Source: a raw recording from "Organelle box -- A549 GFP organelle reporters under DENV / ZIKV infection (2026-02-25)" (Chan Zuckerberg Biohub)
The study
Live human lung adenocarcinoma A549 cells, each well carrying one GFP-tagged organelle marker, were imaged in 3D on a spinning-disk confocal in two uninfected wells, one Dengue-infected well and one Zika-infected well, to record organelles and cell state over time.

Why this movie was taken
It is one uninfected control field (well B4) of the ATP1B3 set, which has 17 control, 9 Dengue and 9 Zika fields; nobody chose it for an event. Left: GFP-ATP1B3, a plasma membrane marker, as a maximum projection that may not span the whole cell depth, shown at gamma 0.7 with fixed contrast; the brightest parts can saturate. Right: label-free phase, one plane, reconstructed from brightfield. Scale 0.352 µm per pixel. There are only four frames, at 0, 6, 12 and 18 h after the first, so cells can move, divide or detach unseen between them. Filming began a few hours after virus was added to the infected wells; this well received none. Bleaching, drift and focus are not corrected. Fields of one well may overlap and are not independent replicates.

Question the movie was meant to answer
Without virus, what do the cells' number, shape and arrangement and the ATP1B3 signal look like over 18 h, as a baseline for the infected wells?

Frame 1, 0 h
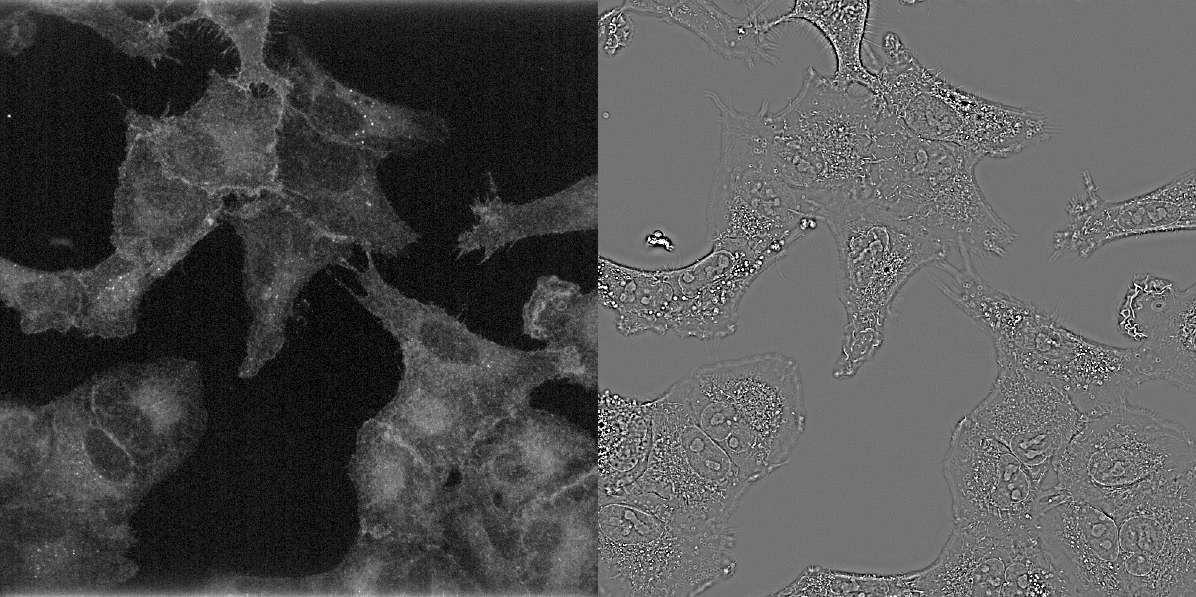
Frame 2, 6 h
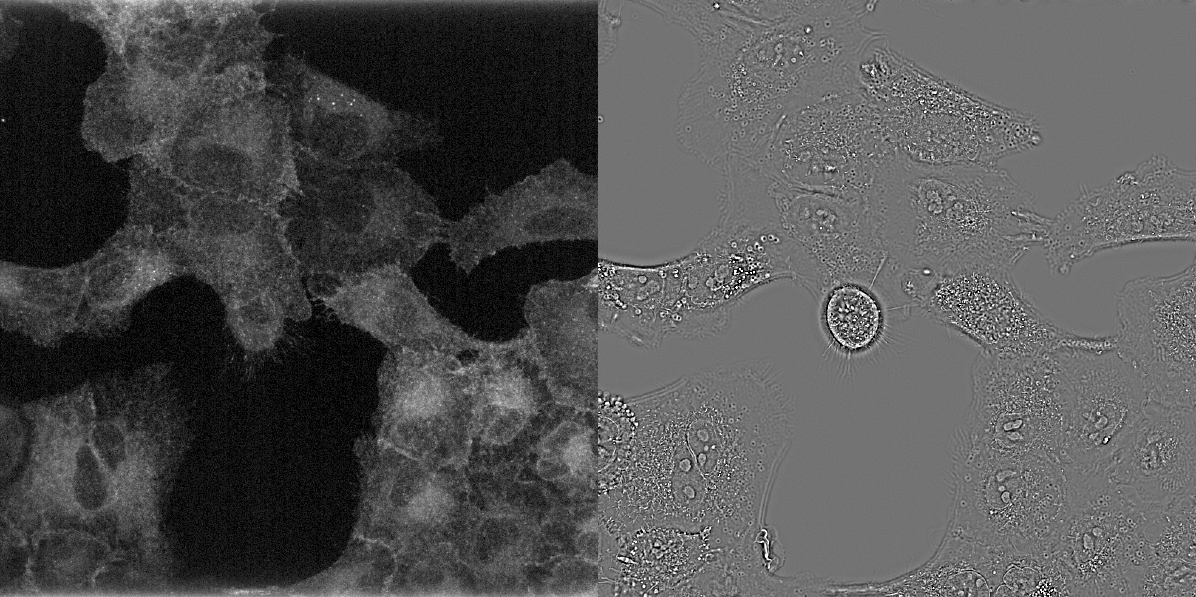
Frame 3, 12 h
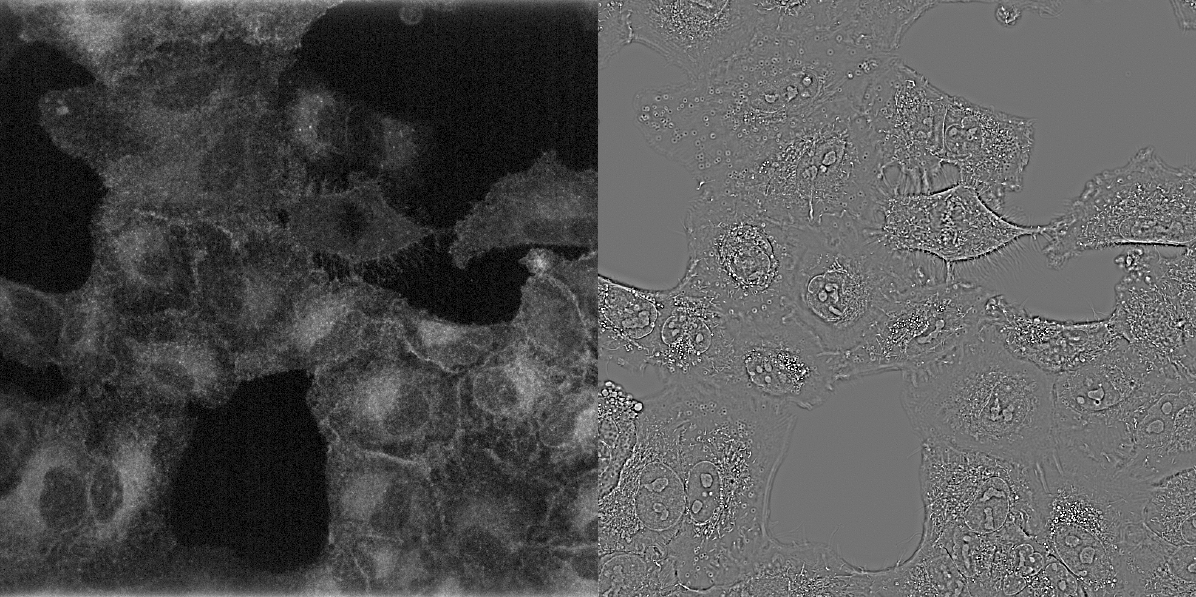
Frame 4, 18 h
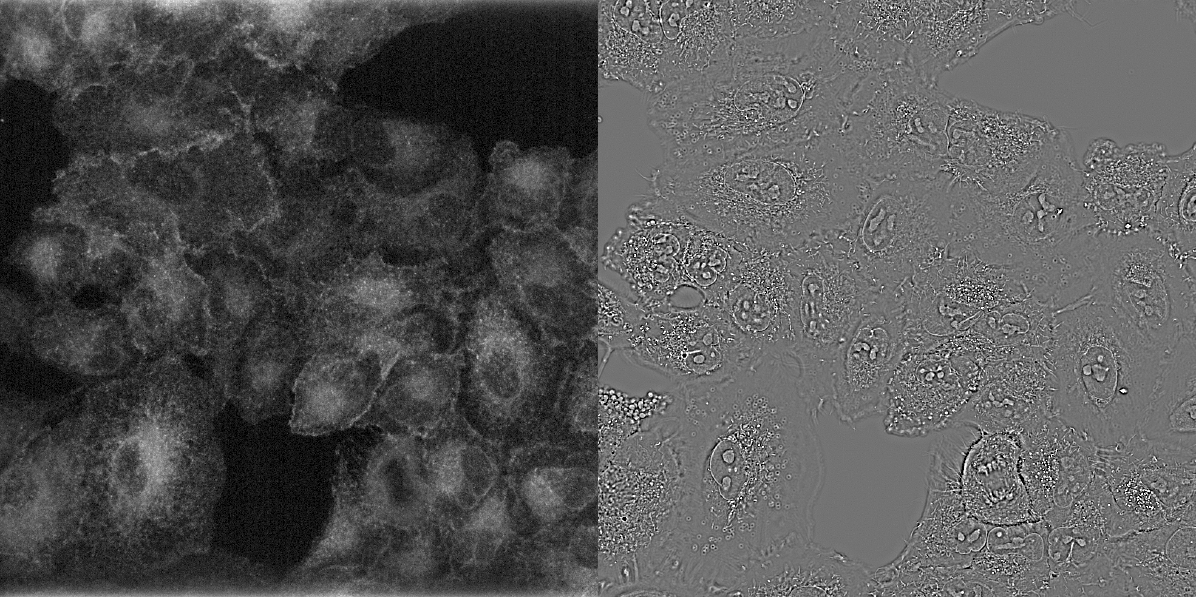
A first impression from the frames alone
Juxtanuclear ATP1B3 often lies on the gap-facing side of the nucleus. The glow is often a one-sided cap. At 12 h the right-hand cell of the lower left pair has its cap to the right of the nucleus, and at least two cells on the opposite bank have theirs to the left, so both banks point at the open ground. The lower left cell at 0 h fits too. Some cells do not, including one in the right-hand group at 6 h and cells inside the sheet. In other migrating cells the Golgi and centrosome turn toward a free edge, so the cap could report a polarised secretory or recycling pool rather than expression level.

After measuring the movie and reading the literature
Sodium-pump glow leans weakly toward open ground
In four fields of uninfected lung cancer cells, the bright patch of a tagged sodium-pump subunit beside the nucleus pointed toward a nearby gap in 51 of 106 scorable cell views, against about 35 expected by chance, but it mostly followed the grainy cytoplasm, pointed away in 17 views, and the cause was not tested.

The tests that would settle the cause, a Golgi, centrosome or recycling co-label and a thickness channel, cannot be run here. What can be measured is direction.

Many A549 cells carry an ATP1B3 cap on one side of the nucleus. Around the lower gap of this movie, 7 of 11 blind-scored views faced the nearest edge within 60 degrees and 2 pointed away; with hand-placed caps, 7 of 14 faced it and 3 pointed away. At 6 h neither of two blind-scored views faced it. The lower-left pair at 12 h is mirrored, one cap toward this gap and one away.

Across four control fields I hid the gap, rotated and mirrored 126 nucleus discs, and scored 106: 51 faced the nearest edge, 17 pointed away, about 35 expected each. Mean cosine was 0.29 +/- 0.06, similar in all four fields from two wells, with 13 of 16 field-frame means positive. Each time point alone gave 0.21-0.35. Cells recur and fields may overlap, so this is support from two wells, not 106 independent cells.

Several measurements go the other way. The automated estimator gives only 0.17, with 45 of 126 facing. My first peak-based method gave -0.01. Nuclei abutting the edge lean away, and pooled near-edge views give -0.03 automatically. The lean exists only when the nuclear rim is about 4-16 um from the gap, and that selection can itself favour gap-side caps.

Caps follow phase granularity (0.59). Where the granular side faces away from the gap, caps lean away too (-0.14, n=40). Caps also point away from the nearest neighbouring nucleus (-0.41). With these in one regression the edge term is small, 0.13 (0.04-0.20), and 0.02 in one field.

I infer that the cap marks organelle-rich or thick perinuclear cytoplasm placed mainly by shape and crowding. Transit through ER and Golgi makes an internal pump pool plausible. The single maximum projection could produce a cap from thickness alone, and gamma display does not matter to direction. Active turning toward the edge is not excluded: the edge term persists, and granularity may be part of a polarised organelle cluster.

The record reports no such analysis. Weak Golgi reorientation measured by the same angle is published for HeLa wounds, and alignment with movement for RPE1. No ATP1B3 or A549 report was found in the searches. The remaining novelty is a modest new case. The GOLGA2 wells would be the first check.

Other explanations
Main causes below compete; percentages for contributors can overlap.
1. Active Golgi/centrosome turning toward the free edge, carrying a pump pool: about 15% as main cause. For: blind lean in 4/4 control fields, none in the interior, small edge term after proxies. Against: reversed in edge-abutting nuclei, zero in the pooled automated measure, edge weight near zero in one field (0.02). No marker, no motion record.
2. Mirror-arranged neighbours or sisters with caps on outer sides: about 10% as main cause, 30% as contributor. For: cap-to-neighbour -0.41; the lower-left pair at 12 h is mirrored, so half the pair contradicts the reader's rule. Against: sisterhood cannot be traced at 6 h spacing; neighbour weight is -0.01 in the 195 hand-scored views.
3. Thickness or projection with no internal pool: about 20% as contributor or cause. A maximum projection of one channel, possibly not spanning the cell depth, could make a cap from thick cytoplasm or stacked membrane. Caps follow texture; about 2x contrast does not exclude this.
4. Scoring or selection artefact for the direction: about 5%. The gap was hidden and blind scores agree with the automated measure (0.85). But I had seen the fields, chose the nuclei by eye, and conditioned on nucleus-to-edge distance, which by itself can favour gap-side caps.

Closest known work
Nearest: PMC10629497 (opened, passages). HeLa scratch wounds; angle between nucleus-Golgi axis and shortest line to the wound edge; weak reorientation at 12 h. Same geometry and weak lean; differs in cell type and in having a Golgi label. Left as new: only that the ATP1B3 signal in A549 control fields shows a similar weak lean, conditional on nucleus-to-edge distance.
PMC8963884 (opened, passages): RPE1 nucleus-Golgi axis aligns with movement; authors say it may follow cell shape passively.
PMC5201024 (opened, passages): Golgi reorientation in HeLa wounds by nucleus-to-Golgi vector.
PMC8192048 (opened, passages): pump subunits assemble in the ER and pass through the Golgi, so an internal pool is expected; no cap direction in the passages read.
PMC3846482, PMC7593626 (abstracts only): Golgi/centrosome toward the leading edge.
Searches 20, 27, 32: no direct ATP1B3 or A549 match, in open-access titles and abstracts only.

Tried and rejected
Brightest-peak detection (border -0.01, main -0.14) was replaced because overlays showed it catching junctions and neighbours. Unblinded hand caps (0.29) could be biased, hence the blind test. Treating views as independent was checked against field-frame means, single time points and resampling of field-frames; the lean survives. Pooling edge-abutting nuclei removes the automated effect and is kept as a limit. Checks stopped on a formatting error after printing the values cited; missing parts were rerun in 23 and 35.

